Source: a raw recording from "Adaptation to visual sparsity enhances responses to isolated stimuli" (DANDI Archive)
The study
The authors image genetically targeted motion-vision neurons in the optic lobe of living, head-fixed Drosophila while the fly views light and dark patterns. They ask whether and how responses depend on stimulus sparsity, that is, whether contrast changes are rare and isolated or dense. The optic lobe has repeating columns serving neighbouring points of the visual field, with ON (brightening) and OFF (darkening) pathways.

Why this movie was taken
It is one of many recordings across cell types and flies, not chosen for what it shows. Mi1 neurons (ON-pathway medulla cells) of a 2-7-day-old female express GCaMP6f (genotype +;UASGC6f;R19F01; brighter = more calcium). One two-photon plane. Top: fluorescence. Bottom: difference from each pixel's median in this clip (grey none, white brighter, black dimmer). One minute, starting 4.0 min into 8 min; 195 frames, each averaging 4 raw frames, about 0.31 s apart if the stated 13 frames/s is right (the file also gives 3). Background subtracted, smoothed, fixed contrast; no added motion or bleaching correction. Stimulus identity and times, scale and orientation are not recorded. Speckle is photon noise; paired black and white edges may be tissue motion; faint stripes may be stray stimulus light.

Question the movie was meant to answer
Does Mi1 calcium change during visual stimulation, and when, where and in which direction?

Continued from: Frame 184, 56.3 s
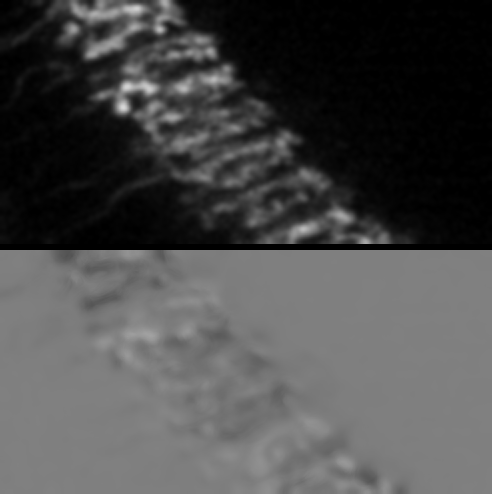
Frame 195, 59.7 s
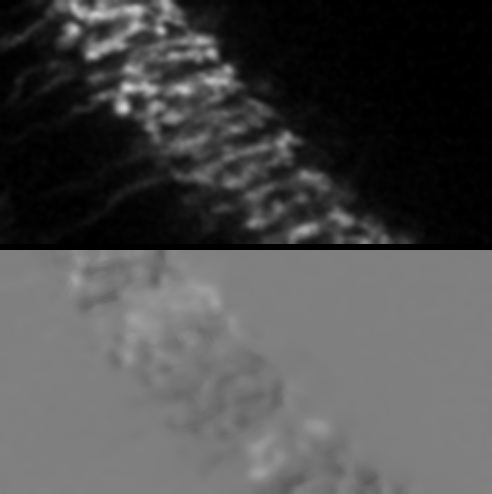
Mi1 calcium drains a little further, then recovers in brief, uneven pulses instead of one strong wave. The middle sinks deepest by 57.5 s, when the far end is also below median, as expected if L1's inhibition persists. The far end recovers to its median first, by 57.8 s. At 58.2 s the leading half rises clearly above median with part of the far half, while the middle only just exceeds it. By 59.1 s the leading half has fallen back and the middle is low again, but the far end is slightly up. A second pulse lights the strands just inside the leading end and the inner far strands at 59.4 s, and has mostly faded by 59.7 s, when the outermost far strands are below median.

Different columns probably see separate contrast changes, as in a spatially patterned stimulus; uneven surround inhibition could add to this. The far end moving slightly ahead in both pulses recalls the far-to-leading waves, but too weakly to establish travel. Neither a uniform flash nor a general change in arousal easily explains the uneven pattern.

Paired edges show tissue displacement at the outermost leading end, mainly at 56.9–57.8 s, so calcium there is hard to judge; the changes farther along the band are better evidence.

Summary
Mi1 neurons report local brightening, column by column. From other work, light makes L1 release less inhibitory glutamate, so Mi1 depolarizes, takes in calcium and excites T4; GABAergic inhibition also shapes this response (PMC6845231). In this movie the array repeatedly leaves and returns to a low-calcium state, deepest at 1.5–2.8, 6–7.4 and 49.5–50.2 s, and low again near 36 s.

Three patterns recur. Broad elevations build in steps, at 7.7–9.8, 22.2–27.4 and 51.7–55.4 s, then mostly collapse within a second or two, probably when darkening restores inhibition; the first fluctuates for about 3 s before falling. Waves cross the array: far to leading end at 15.1–16.0, 16.9–17.8, 44.0–44.9 and 46.8–47.7 s, and the reverse way at 36.6–37.2 s, repeating about once a second until 41 s. Because columns map visual space, moving edges or gratings would explain these; motion across the imaged row instead of along it could give the broad elevations. Finally, separate regions rise unevenly, as at 57.8–59.4 s. Small tissue and focal shifts distort local detail, especially near the knot, but cannot readily produce ordered waves or array-wide changes.

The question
The movie answers this partly. Mi1 calcium clearly changes, in both directions around its median. It is low nearly everywhere at 0.0–2.8, 36.3 and 50.2 s, high across most of the array at 9.8, 17.5, 27.1 and 55.4 s, and split at 44.3 s, when the far half is raised and the leading half is below median. Waves run far to leading at 15.1–17.8, 44.0–44.9 and 46.8–47.7 s and the opposite way at 36.6–41 s. Dips below the median may be only a return to baseline, not active suppression. Without stimulus identity or times, no change can be tied to light, darkness or sparsity, and spontaneous or state-dependent activity remains possible.

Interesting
1. Waves cross the array in both directions at similar speed, about 0.5–0.9 s per crossing: roughly 0.6 s near 15 and 17 s, 0.8 s at 44 s, and 0.6 s the other way at 36.6 and 39.7 s. Mi1 may relay motion without direction preference. I am confident of the order, less of the speeds at this sampling. Faster imaging with bars moving both ways would test it.

2. The outermost leading strands dim faster just before a far-to-leading wave reaches them, at 15.1–15.4 and 44.0–44.3 s, and again at 48.3–48.9 s, when the far end lights up but no wave arrives. This could be surround inhibition running ahead of a bright edge, or local darkening. Confidence is low: few events, each with a sideways tissue shift. The GABAergic feedback cell C2, which contacts Mi1 and pools over neighbouring columns (PMC13211874), is one candidate. Mapping receptive fields with small spots and annuli, with and without blocking it, would separate these.

3. Calcium builds in steps to plateaus, while fast repeats near 40.6 s leave only shallow dips. Calcium or indicator may integrate closely spaced brightenings, so dense stimuli could raise the baseline. Confidence is moderate, because focal shifts probably add signal. Voltage imaging during timed flashes at varied intervals, with motion correction, would show whether the neuron or GCaMP6f does the summing.

